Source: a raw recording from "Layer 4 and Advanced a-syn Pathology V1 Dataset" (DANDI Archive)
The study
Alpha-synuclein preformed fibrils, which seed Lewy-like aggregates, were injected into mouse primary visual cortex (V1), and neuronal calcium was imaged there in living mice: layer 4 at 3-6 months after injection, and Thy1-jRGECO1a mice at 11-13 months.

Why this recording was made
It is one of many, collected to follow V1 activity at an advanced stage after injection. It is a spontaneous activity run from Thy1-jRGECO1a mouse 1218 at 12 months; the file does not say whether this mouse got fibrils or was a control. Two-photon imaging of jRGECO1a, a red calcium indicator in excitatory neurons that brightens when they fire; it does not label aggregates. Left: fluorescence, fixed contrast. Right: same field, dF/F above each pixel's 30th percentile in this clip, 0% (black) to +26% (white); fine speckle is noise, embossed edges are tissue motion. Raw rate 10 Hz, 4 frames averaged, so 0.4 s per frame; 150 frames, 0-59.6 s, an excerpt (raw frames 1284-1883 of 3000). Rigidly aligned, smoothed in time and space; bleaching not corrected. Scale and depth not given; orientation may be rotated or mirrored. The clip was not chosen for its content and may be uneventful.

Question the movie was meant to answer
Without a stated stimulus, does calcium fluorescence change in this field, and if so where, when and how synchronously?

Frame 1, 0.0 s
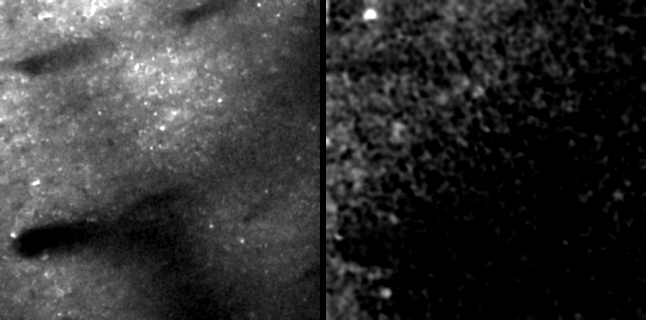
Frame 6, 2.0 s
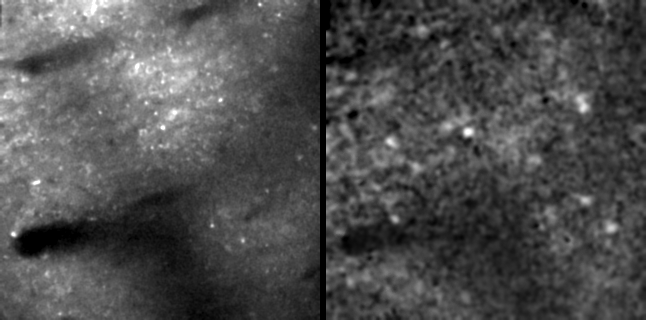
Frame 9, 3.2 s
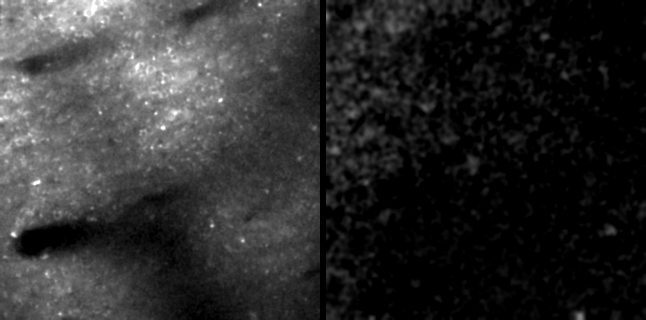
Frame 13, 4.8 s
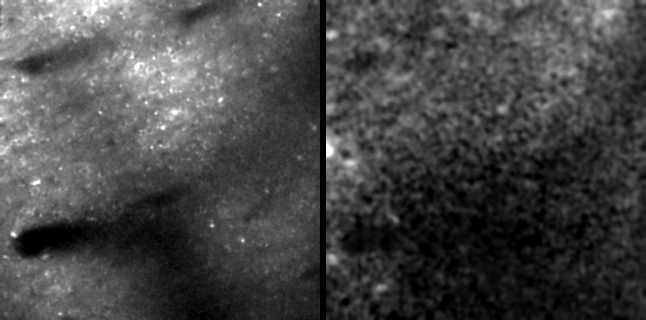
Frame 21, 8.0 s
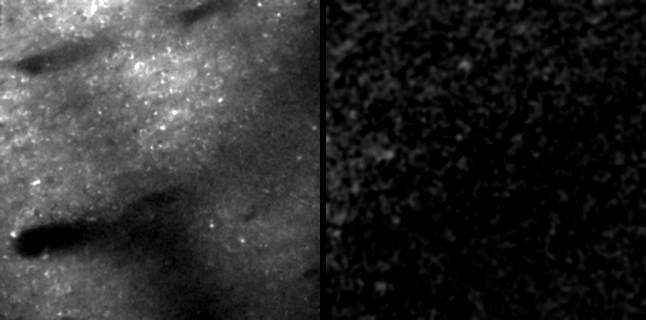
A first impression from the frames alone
The preferred side of neuropil activity reverses over the minute. Frames: in the first 15 s raised neuropil favours the upper and brighter-labelled tissue while the lower far side stays dark (0.0, 4.8, 6.8, 11.6, 13.6 s). The strong events from 18 to 44 s are more even. From about 45 s the upper far field empties first and the activity lies around and below the vessel (45.6, 47.6, 50.8, 53.2, 57.6 s). The notes describe single events but not this slow trend. Inference: the source of drive or local excitability may migrate over tens of seconds. Uncorrected bleaching or a slow tilt of the focal plane would also raise one part early and another late, because each pixel has one fixed baseline.

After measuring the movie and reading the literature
Brightness gradient drifts; activity events do not clearly reverse
Over one minute the resting brightness of the upper half of this mouse visual-cortex image slips by a few per cent while the lower half rises, for a cause not settled here, and the activity bursts show no detectable reversal once each is measured from its own neighbouring quiet moments.

First, what could not be tested. The cause of the slow drift needs a z-stack, an activity-independent channel or the full 3000 frames, and none is available.

Neuropil events recur every few seconds in this Thy1-jRGECO1a mouse, and the two half-fields rise and fall together (event amplitudes correlate at r=0.84). The reader saw the preferred side move from upper to lower tissue. With one fixed baseline that is what appears: the upper half leads in 5 of 6 early, 3 of 11 middle and 0 of 5 late events. Measured from each event's own neighbouring lulls, the counts are 3 of 6, 3 of 11 and 1 of 5. The largest early event, at 2.4 s, favoured the lower half about two to one.

The drift itself is real and sits in the quiet level. The upper-minus-lower difference in lulls falls 4.25±0.80 %/min over 24 lulls, while event amplitude differences change by +0.32±1.83 %/min, or +1.79±1.82 with a running baseline. A large crossover would have been found (98 % power at gain 0.6), a modest one often missed (43 % at 0.3). Dropping the 2.4 s event gives -2.08±1.46 (p=0.17), so a weak reversal stays possible.

I infer, without proof, that the baseline moved because of a small axial or tilt shift or uneven light transmission. Fixed fine structure follows the slow change across tiles (rho 0.54) more than it follows calcium events (0.30), and upper structure falls 2.8±0.6 % with the mean. Several results go against this. The same tile relation is present in 5 of 5 other movies (rho 0.28-0.39). The steadiest puncta dim equally above and below (p=0.61). The lower half brightens 1.5 % without a change in structure, as diffuse calcium would. A tonic calcium change therefore remains a serious rival, at about 30 %. In-plane motion, visible-vessel width and bleaching alone fit poorly.

The coupled pattern appears in 0 of 5 other movies. The same mouse's other 12-month run has no lull drift, and two other mice have smaller ones that their events do not follow. Injection status is not recorded, so nothing here bears on fibrils.

The record reports no such analysis and no paper was found. The nearest paper opened describes haemodynamic occlusion in two-photon imaging, and another describes axial-motion artefacts; both support detrending before reading regional activity. I class the event reversal as a fixed-baseline artefact, with the origin of the drift unsettled.

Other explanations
1. Slow tonic calcium change, falling above and rising below (about 30 % as the cause of the drift). For: the steadiest puncta do not differ between halves (p=0.61); the lower rise is diffuse; the lumen is nearly flat. Against: upper structure falls with the mean, unlike in events. Not excluded.
2. True reversal of event preference (about 10 %). For: 3/6 early against 1/5 late events favour the upper half; slope -2.08±1.46 without the 2.4 s event. Against: full slopes +0.32 and +1.79 %/min, neither distinguishable from zero.
3. Uneven bleaching alone (low): cannot raise the lower half 2.1 %/min; may contribute above.
4. Visible-vessel width (low): widths steady at 32.86, 32.96, 32.94 px and 19.81, 19.98, 19.87 px. Overlying vessels are untested.
5. In-plane motion alone (low): registration leaves the slope.

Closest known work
Nearest: PMC12119086 (passages opened): two-photon GFP signals in mouse cortex change through haemodynamic occlusion, unevenly in space and as large as sensor signals; slow drift removed by an 8th-percentile filter over 66 s. Same: uneven, possibly non-calcium brightness change in V1. Differs: GFP, behavioural triggers; no minute-long gradient in jRGECO1a in the passages read. Left as new: only this one example, of unsettled cause.
PMC7318612 (passages opened): axial shifts of several microns alter fluorescence and mislead activity estimates in V1. Differs: synaptic reporter with a z-reference volume.
PMC5519560 (passages opened): V1 neuropil modulation coherent over at least 200 um, like the correlated half-fields here (r=0.84). Differs: other indicators, evoked noise correlations.
PMC8643497 (passages opened): fibril-injected mice, somatosensory layer 2/3, higher spontaneous activity and synchrony; slow fluctuations subtracted first. No migrating gradient in the passages read.
PMC6181368 (passages opened): Thy1-jRGECO1a mice; lysosomal accumulation gives background fluorescence.
PMC6458908 (not opened): infraslow spiking structure in prefrontal cortex.

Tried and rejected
Half-fields, data-driven regions, six split axes and a 20 s running baseline all show no event trend in the main movie; pre- and post-lull measures have rho -0.30 (p=0.28) and -0.13 (p=0.66). Dropped after checking: my earlier reading that stable puncta dim more above than below, since it fails for the steadiest 40 %. Registration and vessel width did not explain the drift. Template correlation was steady near 0.95-0.97, so no gross focus loss, which also gives no direct support for a focus shift.
Processing: the fixed 30th-percentile baseline and the 60 s excerpt can produce the apparent reversal from a drift. Averaging of 4 frames and smoothing cannot make a minute-long trend, since it is present in the left fluorescence panel, but they blur event timing. Values are 8-bit display inverted to approximate raw units.

